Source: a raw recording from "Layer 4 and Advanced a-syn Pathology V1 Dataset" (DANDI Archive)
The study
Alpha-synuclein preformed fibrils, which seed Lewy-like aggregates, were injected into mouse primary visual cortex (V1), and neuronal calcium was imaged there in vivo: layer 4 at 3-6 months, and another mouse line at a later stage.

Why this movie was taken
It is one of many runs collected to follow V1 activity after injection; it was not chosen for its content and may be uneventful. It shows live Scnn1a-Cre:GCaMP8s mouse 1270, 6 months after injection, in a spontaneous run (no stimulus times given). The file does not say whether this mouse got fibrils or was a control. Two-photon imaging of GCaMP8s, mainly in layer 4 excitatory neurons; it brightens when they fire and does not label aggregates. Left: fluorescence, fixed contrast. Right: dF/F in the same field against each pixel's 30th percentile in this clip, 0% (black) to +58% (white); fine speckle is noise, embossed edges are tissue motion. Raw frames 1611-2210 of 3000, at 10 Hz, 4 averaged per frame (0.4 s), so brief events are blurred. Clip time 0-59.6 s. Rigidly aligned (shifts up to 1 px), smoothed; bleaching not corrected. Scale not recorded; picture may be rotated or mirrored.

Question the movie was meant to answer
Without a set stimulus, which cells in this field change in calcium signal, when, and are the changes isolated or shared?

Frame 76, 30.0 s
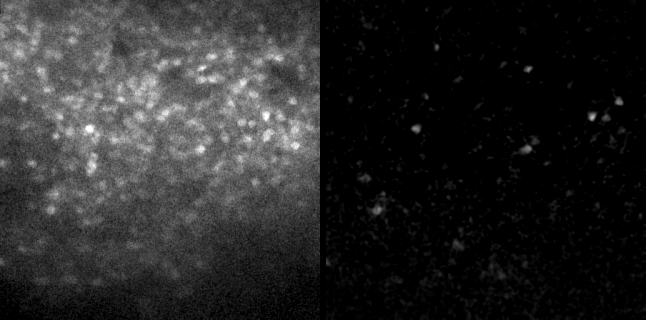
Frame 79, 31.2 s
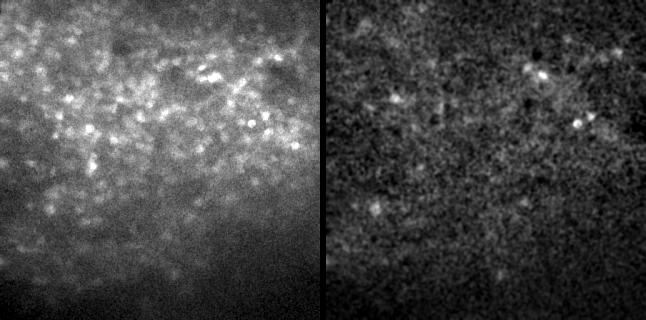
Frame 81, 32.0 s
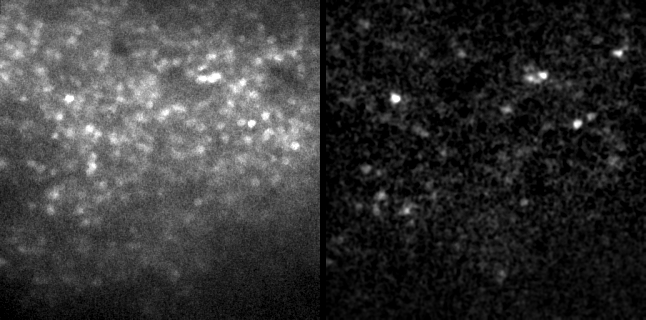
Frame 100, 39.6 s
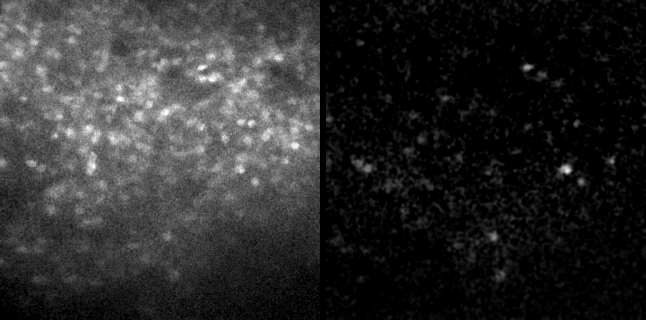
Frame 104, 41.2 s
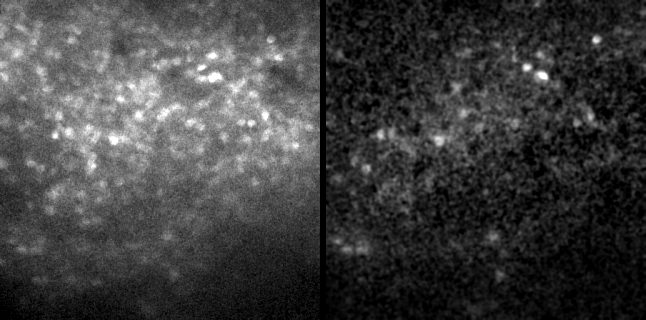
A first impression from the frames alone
One dim-side spot stays weakly raised for about 17 s while background activity comes and goes. Seen: a small spot at one fixed place is above its baseline in sampled frames from 28.8 to 45.6 s. It stays visible when most of the field is nearly black (38.8, 39.6 and 42.4 s) and shows little extra jump when the neuropil rises. The notes mention dim-side activity but do not follow this spot. Known: GCaMP8s decays in a fraction of a second, so one burst cannot leave a signal this long. Inference: tonic low-rate firing, a slow or raised calcium state in one cell, or a slow axial drift that brings a cell into focus. Prolonged calcium elevation would matter in a synuclein study, but treatment is unknown. Dim baseline fluorescence also inflates dF/F.

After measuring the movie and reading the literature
One dim neuron stays active for 26 seconds
One faint cell in mouse visual cortex stayed above its resting brightness for about 26 seconds while flickering, which is best explained by continued firing; bouts this long were rare but also turned up in three of five other movies.

Three tests that would settle this could not be run: spike recording, a depth record, and the full 10 Hz run. The cause is therefore inferred; the brightness change is seen.

The first reader noticed a small spot on the dim side that seemed bright for about 17 s. It is real: one soma-sized cell, visible before, during and after. In the plain fluorescence panel its brightness above the surrounding ring roughly doubles, from 22 to 49 raw units, about nine times the spread at random dim-side sites over the reported frames. It lasts about 26 s, 28.0 to 53.2 s, after a weaker bout at 16-20 s.

The bout is not flat. It fluctuates more than similarly bright regions, loses correlation within 0.8 s, and in 1 of 64 frames returns to baseline; that single frame is weak evidence. The indicator decays in a fraction of a second, so something must renew the signal. Averaging four raw frames cannot create the doubling, but it can smooth separate events into a plateau: simulated random firing near 10 events per second reproduces the observed continuity and variability. The 60 s excerpt sets the baseline and cannot show how often the cell does this.

Axial drift is the main rival. Among 228 unselected cells, the median change was 1.5%, and one changed as much as the spot; none of 38 nearby cells did. The cell's width was unchanged and its position moved 0.5 px. Against this reading, slow components of other cells share more of the spot's time course than chance predicts (78% against a 95th percentile of 70%), two dim-side cells fall while it rises, and its end coincides with 33 of 228 cells stepping down. The bout is thus partly shared, through brain state or small residual movement.

Bouts this long are rare. A test that detects this spot finds about 25 s bouts in 3 of 215 cells here and 5 of 1,086 cells elsewhere, in 3 of 5 movies, and in neither other run of this mouse. About 15 s bouts occur in 46 of 1,086 cells, in 4 of 5. The same neuron, found in the grating run, showed none. My earlier wider count was inflated by drift.

The dataset record is silent and no source paper was found. The nearest paper, PMC6458908, already shows mouse cortical neurons changing firing over tens of seconds, partly with arousal. What is left is one further example. Treatment is unknown, so no link to synuclein can be made.

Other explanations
1. Axial drift or slow tissue movement, about 12%. No z-stack or depth record, so this cannot be tested directly.
For: five leading components of other cells account for 78% of the spot's variance (circular-shift median 64%, 95th percentile 70%), more than for about 98% of other cells; components correlate up to 0.38 with sub-pixel y shift. Dim-side cells (240,42) and (263,70) fall by 23 and 18 units over the same frames. 33 of 228 cells step down and 7 up at the bout's end.
Against: with unselected cells and 20th-percentile images, the median change is 1.5% (228 cells) and 3.6% (38 cells within 90 px). 38 of 228 change by over 25%, but only 1 of 228 and 0 of 38 by as much as the spot. Patch structure in bout versus rest correlates at 0.957, no worse than within the bout (0.953). Width and position are constant. At onset 8 cells step up and 9 down. Forty cells chosen for stability change by 1% on average (weak test). Somata change little with micron-scale axial motion (PMC7318612).

2. Raised calcium without matching spikes, or impaired clearance, about 6%. Against: fast fluctuation and full recovery in the clip. Not excluded, because spikes were not recorded.

3. Neuropil or an overlapping process or second cell, about 6%. For: a small tail in the difference image and a roughly 1 px offset of the added light. Against: same width, survives neuropil subtraction.

4. Display, baseline or noise, under 1%: 0 of 150 cell-free sites gave runs of 5 s, and 0 of 157 gave a matched 15 s bout.

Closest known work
- PMC6458908 (opened at passages), nearest: electrodes in head-fixed mouse prefrontal cortex show single neurons changing firing rate over tens of seconds, largely tied to arousal, some positively and some negatively; it cites similar V1 findings. Same: slow, partly shared single-cell modulation. Different: spikes not calcium, another area, no synuclein. Left as new: only one more example, in a layer 4-targeted calcium movie.
- PMC8643497 (opened at passages): two-photon imaging of layer 2/3 somatosensory cortex 9 months after striatal fibril seeding; increased spontaneous activity and synchrony, unaltered transient kinetics. Different layer, area and indicator; no single-cell plateau seen in the passages read; treatment here unknown.
- PMC10060165 (opened at passages): jGCaMP8s half-decay about 0.2 s in the fly visual assay, far shorter than 26 s.
- PMC7318612 (opened at passages): axial-motion artefacts strongly affect boutons, somata comparatively little.
- PMC5766587 (opened at passages): cortical slices show firing fluctuations up to tens of seconds and anti-correlated ensembles.

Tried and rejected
- Withdrawn claim: 'many cells in all movies do this'. The first detector (no detrending) found runs of at least 15 s in all six movies, but drift inflated it. A stricter step-onset detector found them in 4 of 5 others (0, 8, 4, 8, 5 cells; folders other4, other6, other3, other2, other5), but scored the spot itself at only 5.2 s, so it is not a matched test. The matched detector does find the spot, at 24.8 s, and its counts are the ones used. It misses the spot at shorter windows, so those counts are a separate, looser comparison.
- Baseline/display artefact: left panel gives the same trace.
- In-plane motion: local block shifts at most about 0.2 px; frame-wise shifts correlate with the spot at -0.24 and 0.16.
- Fully isolated event: too strong. Cell (246,132) tracks the spot at r about 0.7.
- First centroid test suggested a shift (1.1 px); it used a flat background on a steep brightness gradient. With a fitted surface it fell to 0.5 px.
- Frame 88 dip is not a field-wide event: 5 of 228 cells dip, median 4.
- rec_16239097 is a different field (peak correlation 0.07), so this cell cannot be followed there.
- Not possible: 10 Hz frames, whole-run baseline, z-stack, behaviour, treatment.

